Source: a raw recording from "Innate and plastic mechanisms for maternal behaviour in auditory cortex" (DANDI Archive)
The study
Pups away from the nest emit ultrasonic distress calls, and virgin female mice can learn to retrieve them while co-housed with a mother and litter. The authors imaged calcium in excitatory or inhibitory neurons of female auditory cortex while playing tones, pup calls, and calls morphed faster or slower, to ask how much call sensitivity is innate and how experience and oxytocin shape it.

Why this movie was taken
It is one recording of many, made to compare responses before and after co-housing; it was not chosen for what it shows. Mouse NV41 (C57BL/6 in the metadata) is a pup-naive virgin at baseline. In vivo two-photon imaging of a calcium indicator (type not recorded) in inhibitory neurons; a cell brightens as calcium rises with firing. One grey panel. The session name lists calls j1a and j3a (non-prototypical) and j8a (prototypical, the commonest inter-syllable interval); sound times are not stored. 230 frames, about 0.26 s apart, 0 to 58.62 s, from raw frames 876-1109 of 1220. Running mean of 5 frames (1.3 s) and slight smoothing blur fast changes; contrast is fixed; motion and bleaching are uncorrected; fine flickering grain is photon noise. Scale not recorded; the view may be rotated or mirrored.

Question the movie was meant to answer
Do inhibitory neurons change brightness while calls are played, which ones, and when?

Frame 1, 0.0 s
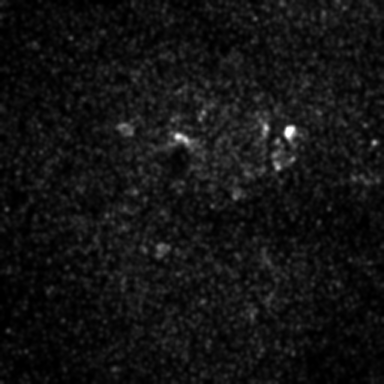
Inhibitory neurons, a minority of cortical cells, are scattered here among unlabelled excitatory neurons in the auditory cortex of a virgin mouse with no pup experience. Sound-driven input from thalamus and neighbouring excitatory cells makes them fire. Each spike opens voltage-gated calcium channels, and the indicator brightens within a fraction of a second, then fades more slowly. The GABA they release limits how strongly and how long excitatory neurons respond, so they could help set which call rhythms the cortex favours. The recording asks which of them respond to prototypical and non-prototypical calls before maternal experience.

Only a few cells stand out, as expected of a sparse class at low resting calcium. One cell forms a rough ring with a dim centre, the usual look of an indicator kept out of the nucleus. The compact, very bright body beside it could be an active neuron, a strong expresser, or an unhealthy cell filled with indicator; one frame cannot separate these. A bright curved structure borders a dark round gap, probably a blood vessel or an unlabelled cell body. Several fainter somata lie farther away, and the weak haze between them probably includes out-of-focus dendrites and axons. This frame gives the starting brightness, and only later changes can reveal firing.

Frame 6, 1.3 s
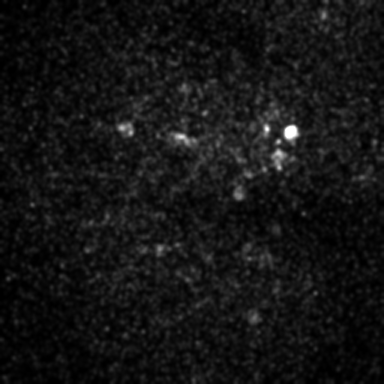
Several interneurons probably raise their calcium together as the movie opens. Over 1.3 s the very bright cell brightens by about a third, the upper part of the ring-shaped cell beside it roughly doubles, and the soma at the far end of the row gains about 40%, as does the small round cell below the pair. The curved structure over the dark gap does not brighten, so this is not a change in the whole field. Shared thalamic or local excitatory drive could recruit several inhibitory cells at once; in visual cortex, PV and VIP interneurons are highly synchronised (PMC6557841).

The tissue slips sideways by less than a tenth of a soma width, so lateral movement explains little of this. A small shift in depth, which leaves no sideways trace, remains possible. The ring-shaped cell loses its dim centre, but photon noise can redraw so faint an outline between independent averages, and the change says little about depth. Part of the very bright cell's growth is its display saturating. No sound times are stored, so the rise cannot be tied to a call.

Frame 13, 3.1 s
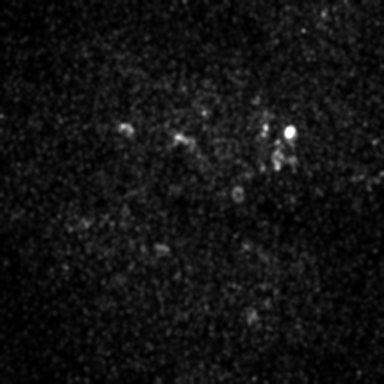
The opening rise ends as calcium clearance after firing would end it, each cell with its own time course. The very bright cell peaks at about 2.0 s and has lost roughly a fifth of its brightness by 3.1 s. The former ring cell starts down sooner, dropping by about a fifth within 0.7 s, while the distant ring cell holds its level until about 2.8 s and only then begins to fall. One shift of the focal plane should act on all of them at the same moment, so these staggered declines weakly favour calcium, and the tissue moves sideways by less than a tenth of a soma width.

The very bright cell looks smaller and more oval mainly because less of it now saturates the display. The small round cell shows a bright rim and dim centre at 3.1 s, which could be cytoplasm around a nucleus that excludes indicator. That pattern is brief and no larger than photon noise allows in so dim a cell, so it is not evidence that the plane moved.

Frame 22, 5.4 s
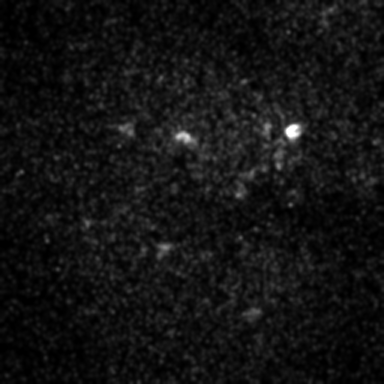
The tissue now slides sideways, the first clear movement of the recording, so brightness changes after about 4 s are hard to read as firing. Between about 4.1 and 5.6 s all the cells slip together by roughly a fifth of a soma width. As they do, the rod-shaped cell (the curved structure) brightens by about a quarter and a faint soma beyond its dark gap brightens too, while the former ring cell and the distant ring cell fade. Mixed changes locked to a slide suggest that the focal plane crosses them at a different level. In other awake two-photon work, axial shifts of a few microns make small structures appear brighter or dimmer (PMC7318612).

The very bright cell dims until about 3.6 s, while the tissue is still, which fits calcium clearance. It then recovers by about a third, to 5.4 s, mostly during the slide, so new firing and movement cannot be separated. Its small notch at 5.4 s is no deeper than noise would make, and does not show a nucleus.

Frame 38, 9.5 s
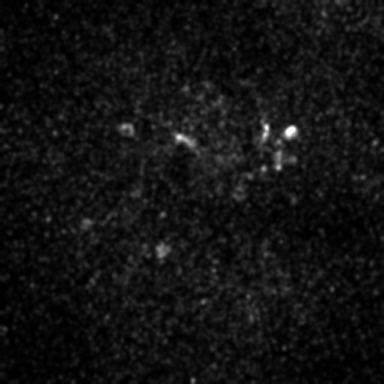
The tissue stays displaced until about 8.4 s and then slides back, and the rod-shaped cell follows that movement more closely than it would follow firing of its own. It peaks at about 6 s with the tissue near its greatest displacement, and by 9.5 s, with the tissue returned, it is a third dimmer. The faint soma beyond the dark gap peaks at the same moment. A change of level through sloping cells explains the pair, though some calcium entry could be hidden in it.

The very bright cell stays bright until about 8.4 s and loses a quarter of its brightness by 9.5 s. Calcium clearance could do this, but the fall comes during the return slide. The distant ring cell hardly changes, and its small ring at 9.5 s is within photon noise.

The beaded segment beside the very bright cell was visible at the start and brightens by about a third by 6 to 7 s. It is probably a dendrite or a cell edge; cortical interneurons are largely spineless (PMC3691262). Its gain may be focus or calcium.

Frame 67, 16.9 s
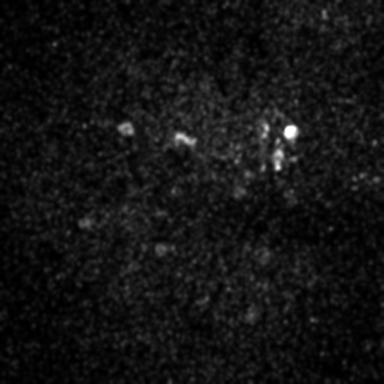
The very bright cell gives a good candidate for a calcium response at about 15 to 17 s, joined by the former ring cell. It dims to about 11.5 s, brightens by 60% to 13.3 s and dims again by 14.6 s, but the tissue makes small slides through most of that time. From about 14.8 to 16.4 s the tissue is nearly still. In that quiet the very bright cell rises again, by about 80% to 16.9 s, most of it within 1.5 s, and the former ring cell's upper part rises just as much in about 1 s. A further small slide at 16.6 to 16.9 s covers only the end of this.

Two neighbouring interneurons rising together fits common excitatory input. The rod-shaped cell gains less and the faint soma beyond the dark gap does not rise, so this is not a brightening of the whole field. A pure depth shift that moved nothing sideways cannot be excluded. The very bright cell's notch when dim is within photon noise. Without sound times, none of this can be tied to a call.

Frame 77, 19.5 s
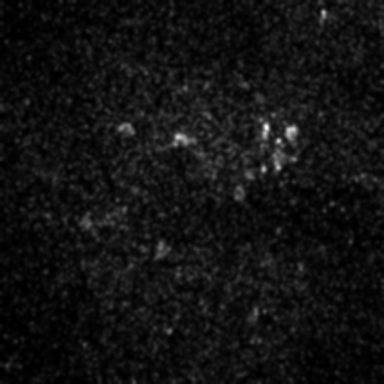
The very bright cell and the former ring cell now dim as calcium clearance after firing would make them, in tissue that hardly moves. The very bright cell loses about 45% of its brightness steadily from 17.2 to 19.2 s. The former ring cell's upper part falls faster, by about a third within 1 s, and then levels off. The distant ring cell, which rose only slightly, also slips back by a quarter. Lateral movement over the whole interval is less than a tenth of a soma width.

This strengthens the reading of the rise before 16.9 s as shared firing. Pumps and exchangers restore calcium at different rates in different cells, and each may have fired for a different time. The 1.3 s averaging adds its own smear.

The small round cell and the distant ring cell seem to change outline, but in cells this dim such changes are no larger than photon noise, so they do not argue for a new focal level. The beaded segment brightens modestly as the bright cell dims. A change of depth without sideways motion is still possible.

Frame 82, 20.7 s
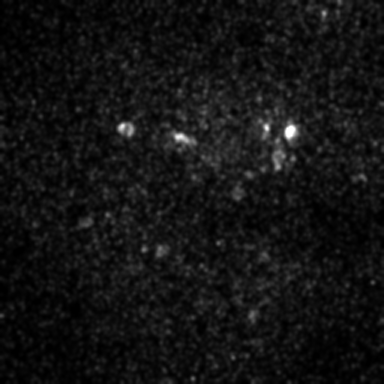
Two separated interneurons start to brighten together, as they would if a burst of firing had raised their calcium. The very bright cell and the distant ring cell are both dim until about 20.0 s, and each gains roughly 70% by 20.7 s. The tissue is almost still, slipping sideways by less than a twentieth of a soma width. The rod-shaped cell, which lies between them, gains little, and the beaded segment and the faint soma beyond the dark gap do not brighten. Movement would have to pick out two cells at opposite ends of the row and spare those between, so shared excitatory drive is the simpler account, although a small change of depth cannot be excluded.

The former ring cell gains only slightly so far, so the cells are not rising in lockstep. The averaging spreads even an abrupt calcium rise over about 1.3 s, which leaves the order of onset uncertain. The bar seen across the distant ring cell is within photon noise and need not be a cell structure.

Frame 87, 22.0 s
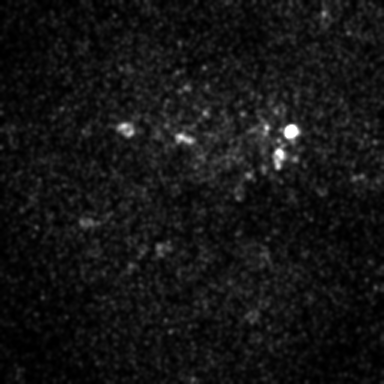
The former ring cell joins the other two, making this the broadest rise so far and probably a shared calcium response. Its upper lobe doubles between 20.7 and 22.0 s, mostly from 21.0 to 21.8 s. The very bright cell climbs another quarter into display saturation, so its true rise may be larger, and the distant ring cell peaks at about 21.2 s. A faint soma far across the field from them brightens by about 40% as well. Thalamic or local excitatory input reaching several inhibitory cells would do this, and their GABA would then restrain the surrounding excitatory neurons.

The tissue shifts by less than a tenth of a soma width. The rod-shaped cell and the faint soma beyond its dark gap stay level, and the haze between cells changes by only about a tenth, so neither a slide nor a whole-field brightening explains the event. An axial shift that happened to favour four cells remains a weaker alternative.

The lobe has a steadier bead beneath it. Together they form the former ring cell's soma, or a soma with a process against it.

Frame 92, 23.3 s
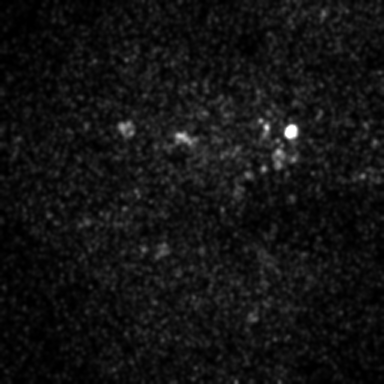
The shared rise now decays, as falling calcium would make it, and the tissue is again nearly still. The former ring cell's upper lobe loses half of its brightness between 22.0 and 23.3 s, most of it by 22.8 s. The distant ring cell falls by about a quarter and the far faint soma by about 40%. The very bright cell falls only about a tenth, though its display is saturated and could hide more. Sideways movement is less than a twentieth of a soma width.

Cells that rose together and then fade at different speeds fit clearance by pumps in each cell, or some cells firing for longer. The former ring cell's fall is about as fast as its rise, close to the limit set by the averaging.

The rod-shaped cell changes little. The former ring cell looks patchy as it dims, and the distant ring cell's centre seems to fill, but neither change exceeds photon noise. The dark gap below the rod-shaped cell persists, probably an unlabelled vessel or cell body.

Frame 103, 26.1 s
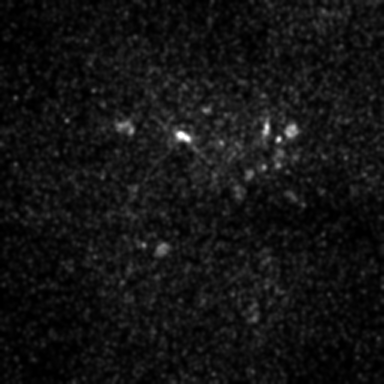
The very bright cell and the distant ring cell go on dimming, probably by calcium clearance, before the tissue slides and brings the rod-shaped cell into better view. The very bright cell falls steadily, losing about a quarter of its brightness by 24.6 s and nearly half by 26.1 s. The distant ring cell loses a fifth by 24.6 s, then recovers slightly. Both falls are well under way before the main slide, which runs from about 24.8 to 26.1 s and carries the cells about a tenth of a soma width.

The rod-shaped cell brightens by about a third during that slide, and faint, thin processes appear, probably its dendrites. Spikes spreading back into dendrites could raise calcium in both. A plane moving into the cell would also reveal them, and the timing with the slide makes that likelier. A bright bead between the very bright cell and the former ring cell, and a soma below them, emerge at the same time. The very bright cell's patchy interior is close to noise and does not show a nucleus.

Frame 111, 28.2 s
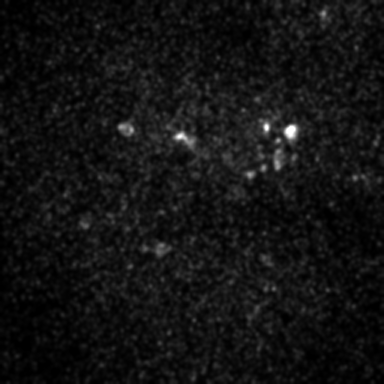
The rod-shaped cell fades as the tissue slides back, which weakens the idea that firing lit its dendrites at 26.1 s. The return runs mainly from about 26.6 to 28.2 s. The thin processes go first, the soma then dims by about a quarter, and the soma below the very bright cell fades with them. Calcium clearance could dim a soma and its dendrites, but it would not move the tissue.

The very bright cell rises by about 70%, most of it within about a second from 26.6 to 27.4 s, and holds to 28.2 s. The distant ring cell stays level and the former ring cell gains only a little late, so this rise is largely the cell's own. A burst of spikes could produce it, but the return slide overlaps it, and this is a weaker candidate than the rise at 20 to 22 s. A rim with a dim centre appears at about 26.6 s and is brief; it only hints at a nucleus.

The beaded segment shortens yet stays bright, so it does not simply mirror the very bright cell.

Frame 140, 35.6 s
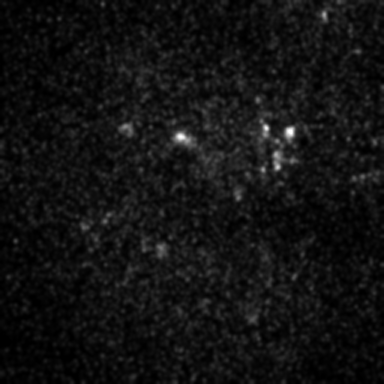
The very bright cell and the distant ring cell brighten again and then decline, probably with a calcium component, and the decline falls while the tissue is steady. The very bright cell is near full at 29 to 30.5 s, then loses half of its brightness by 33.0 s. The distant ring cell peaks twice, at 29.7 and 31.2 s, and has lost a third by 32.8 s. The former ring cell's upper lobe peaks at 29.4 s and has halved by 33.3 s while the bead beneath it stays bright, so lobe and bead do not carry the same signal. Small slides accompany the rises from about 28.9 to 30.5 s, but little lateral movement follows.

Three cells at separate places falling over the same 3 s fits clearance after shared firing; slow drift in depth could mimic it. The very bright cell then partly recovers to 34.3 s, dips again at about 35.1 s, and is rising at the end.

The rod-shaped cell brightens by about a fifth at 34 to 35.3 s with no slide and no visible dendrites, a small change that could be its own calcium.

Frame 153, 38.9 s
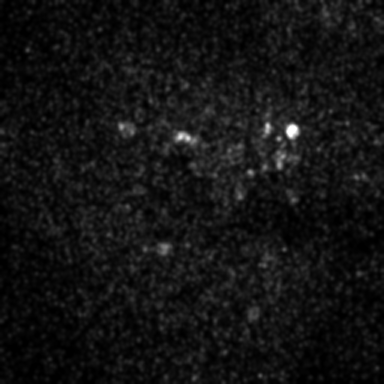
The very bright cell and the distant ring cell rise together once more, probably by firing, before the tissue begins to slide. From 35.6 s the very bright cell brightens by about 60% to 36.9 s and the distant ring cell by about 80% to 37.1 s, while the tissue is still. The former ring cell stays level at a moderate brightness, and the rod-shaped cell dims, so the whole field is not brightening. Two cells at opposite ends of the row rising within the same second repeats the pairing at 20 s and supports common input to them.

The tissue then slides by more than a tenth of a soma width between about 37 and 38.9 s. During it the distant ring cell loses a third of its brightness, the former ring cell fades, and the rod-shaped cell recovers slightly. Clearance and movement cannot be separated here. The very bright cell falls only about a tenth from its peak, which may be sustained firing, slow clearance, or a thick soma that stays in the plane.

The diagonal row of beads beside the former ring cell is clear at 36.6 s, probably a process crossing the plane.

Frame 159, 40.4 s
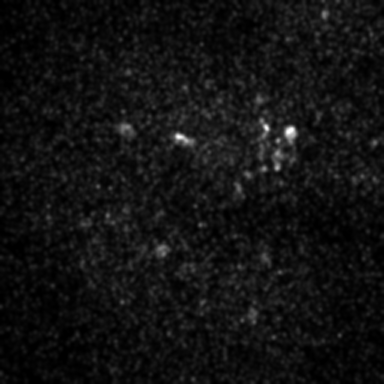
The tissue slides back, and the very bright cell's fading during it could be calcium clearance, movement or both. All the somata slip sideways together by more than a tenth of a soma width between about 39 and 40.4 s, while the very bright cell loses about a quarter of its brightness, keeping a bright upper part above a dimmer lower edge. The soma that had appeared below it dims as the tissue returns.

In the diagonal row beside the former ring cell, the outer bead dims by about 39.7 s while the next one inward brightens to about twice its earlier level. A back-propagating spike would light both almost together at this frame rate, so one-after-another brightening better fits a tilted dendrite or axon passing through focus, although local calcium entry cannot be excluded.

The beaded segment lengthens into a hooked process over the same second. The rod-shaped cell and the distant ring cell change little, and no interneuron shows an isolated response.

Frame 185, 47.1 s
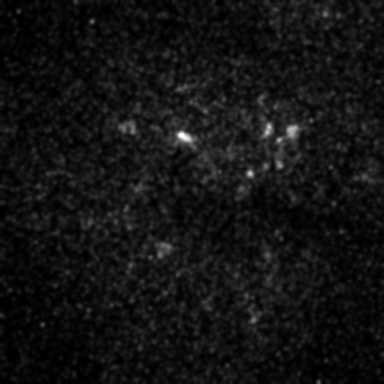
The tissue moves in two bouts, at about 40.7 to 44.0 s and from 45.6 s on, and the rod-shaped cell brightens in both, so its rises are weak evidence for firing. It gains nearly half by 42.2 s, falls back as the tissue returns, and brightens again from about 46.6 s to a compact, saturated soma at 47.1 s. A bout at 26.1 s lit it in the same way. Spikes could contribute, but repeated brightening whenever the tissue is displaced is better explained by the plane entering the cell.

The very bright cell does not simply follow. It rises by 40% to 43.0 s, loses more than 40% by 44.3 s, recovers by half to 45.6 s and fades again by 47.1 s. Its recovery begins while the tissue is fairly still, so a brief burst of firing is possible there. The distant ring cell also peaks, at about 43.5 s, and the former ring cell stays dim.

One bead in the diagonal row brightens by 47.1 s, probably a process entering focus, though local calcium entry is possible.

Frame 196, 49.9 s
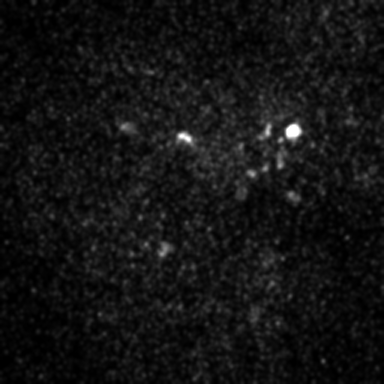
The very bright cell gives the steepest rise so far, probably a burst of firing, while the rod-shaped cell's brightening belongs to the tissue's largest slide. The very bright cell first fades to its dimmest level at about 48.1 s, then almost triples, with most of the rise between 48.9 and 49.9 s. Its display saturates at the end, so the true rise is larger. The averaging could stretch an abrupt calcium rise to this length.

The tissue reaches its greatest displacement, about a fifth of a soma width from its usual place, at 48.4 to 48.9 s. The rod-shaped cell peaks then, with a thin process beside it, and a soma below the very bright cell emerges by 49.4 s; both are probably brought in by the plane. At 49.4 to 49.7 s the rest of the field resembles 26.1 s more than almost any other moment, yet the very bright cell was dim then and is bright now. Position therefore does not set its brightness, which favours calcium, although a small depth difference cannot be excluded. The former ring cell and the distant ring cell stay dim.

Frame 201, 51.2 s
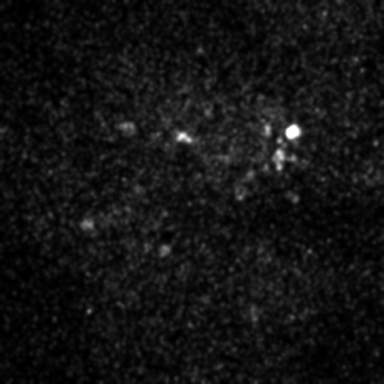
The former ring cell and a far faint soma across the field begin to brighten together, as shared input would make them, but the tissue is sliding back and the start cannot be isolated. The former ring cell's upper lobe more than doubles between 49.9 and 51.2 s, mostly after 50.4 s, and a faint side projection appears, perhaps a process. The far soma, hardly visible before, more than doubles over the same second. The bead below the lobe gains about a third.

The rod-shaped cell and the soma below the very bright cell dim over the same time, as they did at the end of earlier slides, and the beads of the diagonal row fade. Those changes belong to the returning tissue. The two rising cells did not behave this way on earlier returns, which weakly favours calcium in them.

The very bright cell stays saturated after its rise at 49 s and dims only slightly. Continued firing or slow clearance could sustain it, and saturation would hide a moderate fall. The small round cell's ring at 51.2 s is within photon noise.

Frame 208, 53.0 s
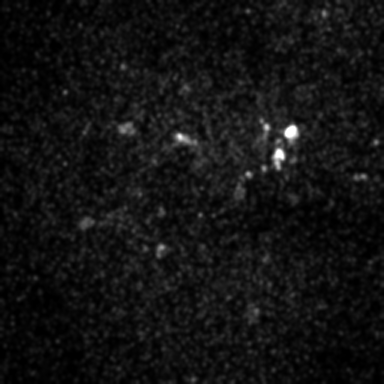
The former ring cell reaches its brightest state of the recording so far, probably a strong calcium response. Its upper lobe climbs to saturation at about 52.2 s, roughly six times its level at 48.9 s, and falls only about a tenth by 53.0 s. The far faint soma peaks at the same time, at nearly four times its level at 49.4 s, and then declines. Two interneurons so far apart sharing an onset and a peak suggests common drive rather than light spilling from one into the other.

The tissue slides back until about 52 s, so movement may add to the rise. It cannot readily explain the size: at similar sideways positions earlier, the lobe was about half as bright or less. The rod-shaped cell dims and the distant ring cell changes little. A depth change confined to the two bright cells is unlikely but not excluded.

The bead below the lobe changes much less than the lobe, as at 33 s, so it may be a separate process or a part of the cell with a steadier signal. The very bright cell remains saturated, so whether it fires with them cannot be judged.

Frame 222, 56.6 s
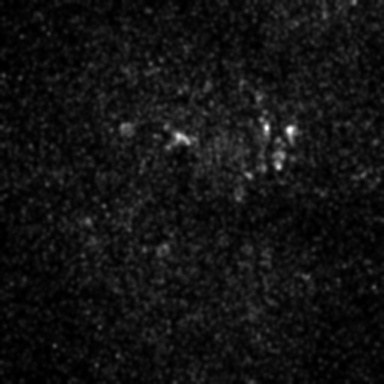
The shared rise decays as calcium clearance after firing would make it, with little movement of the tissue. The former ring cell's upper lobe loses a third by 54.3 s and more than half by 56.6 s. The very bright cell drops by a quarter to about 54.3 s, holds a plateau until about 55.5 s, then falls again. The far soma dims at first, returns to a smaller peak at about 55.5 s and fades, which could be a second, weaker burst.

The tissue shifts by no more than a tenth of a soma width. The bead below the lobe stays bright throughout. That argues against a loss of focus on the whole structure, and it fits the bead being a separate process or a steadier part of the cell; it does not count against firing in the lobe.

The rod-shaped cell stays level, then gains slightly by 56.6 s with short branches and nearby beads, probably dendrites. A tail below the very bright cell is clear at 56.6 s and may be a dendrite base or an abutting process that shows when the soma is dim. Apparent ring and disc changes in the faint cells are within photon noise.

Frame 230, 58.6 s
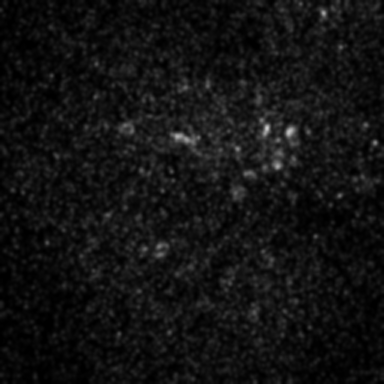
The brighter interneurons sink to low levels as the recording ends, probably as calcium clears without new firing. The very bright cell loses another quarter of its brightness and the former ring cell nearly a third, completing the decline from about 52 s, and the far faint soma fades by almost half. The rod-shaped cell keeps its level until about 56.8 s, then loses its short branches and about a quarter of its brightness. The background hardly changes, so a loss of laser power or a bleached field does not explain the fading, and the tissue moves by less than a tenth of a soma width. A slow drift in depth remains possible.

The small round cell and the faint soma beyond the dark gap do not dim with them. The rings and bars that seem to form in the faint cells are within photon noise.

Over the whole recording, a few interneurons brighten repeatedly, sometimes together, in ways that look like calcium transients. Without sound times, none can be called call-responsive or unresponsive.

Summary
Inhibitory interneurons in auditory cortex fire when thalamic and local excitatory input drives them. Spikes open calcium channels, the indicator brightens, and pumps then clear the calcium more slowly. In other work, the GABA they release limits how strongly and how long excitatory neurons respond to sound.

In this pup-naive virgin, a few sparse cells brighten and fade repeatedly, probably by calcium. The very bright cell rises by about 80% to 16.9 s, doubles from 19.5 to 22.3 s, stays high near 29 to 30.5 s, rises to 36.9 s, and almost triples from 48.1 to 50.2 s; it usually fades over 2 to 4 s. The former ring cell's upper lobe rises at 16.9 s, doubles at 21.0 to 21.8 s and rises sixfold to 52.2 s. The distant ring cell peaks at 21.2, 29.7, 31.2 and 37.1 s. When the very bright cell is high, the former ring cell is also about 75% brighter on average, while the rod-shaped cell, the beads and the haze differ by a tenth or less.

The tissue also slides sideways as a unit, by up to about a fifth of a soma width from its usual place, at about 4 to 9, 25 to 28, 37 to 44 and 46 to 52 s. The rod-shaped cell brightens mainly then, so much of its change is probably movement. Several cells are dim at the end.

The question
The movie answers this in part. Inhibitory neurons do change brightness: the very bright cell, the former ring cell, the distant ring cell and a far faint soma, at the times above. The rises at 15 to 16.9, 20 to 22 and 35.6 to 37 s come mostly in still tissue and are the better evidence for firing, with the very bright cell's at 48.9 to 49.9 s and the former ring cell's to 52.2 s, which overlap a slide but exceed what position explains. The rod-shaped cell's rises at 6, 26, 42 and 48 s come with slides and are not good evidence. Changes of outline in the faint cells are no larger than photon noise. Depth was not recorded, so a small axial shift cannot be excluded; elsewhere such shifts of a few microns make small structures brighter or dimmer (PMC7318612). Without sound times, no change can be assigned to a prototypical or non-prototypical call, or to silence.

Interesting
1. The very bright cell and the former ring cell tend to brighten together (correlation about 0.5), and so do the former ring cell and a far soma (about 0.65), even after sideways movement is allowed for. Common input is likely, since PV and VIP interneurons in visual cortex are highly synchronised (PMC6557841); a shared depth shift is the rival. Confidence is moderate. Recording with a calcium-independent marker and stored sound times would separate shared sound responses, spontaneous activity and movement.

2. The rod-shaped cell shows thin, straight processes at 26.1 s and beside its soma at 47.6 to 48.1 s, both during slides. They are probably dendrites entering focus; back-propagating spikes lighting them is less likely. I am fairly sure they are processes, but unsure of activity. Fast multi-plane imaging with a calcium-independent fluorophore would separate the two.

3. The very bright cell looks solid on average when dim, with no clear dark nucleus, and yet its brightness changes two- to threefold. It may be strongly expressing, with indicator partly in the nucleus, but still active, which argues against an inert, dying cell. Confidence is low to moderate. A depth stack at lower gain with a nuclear marker would test this.

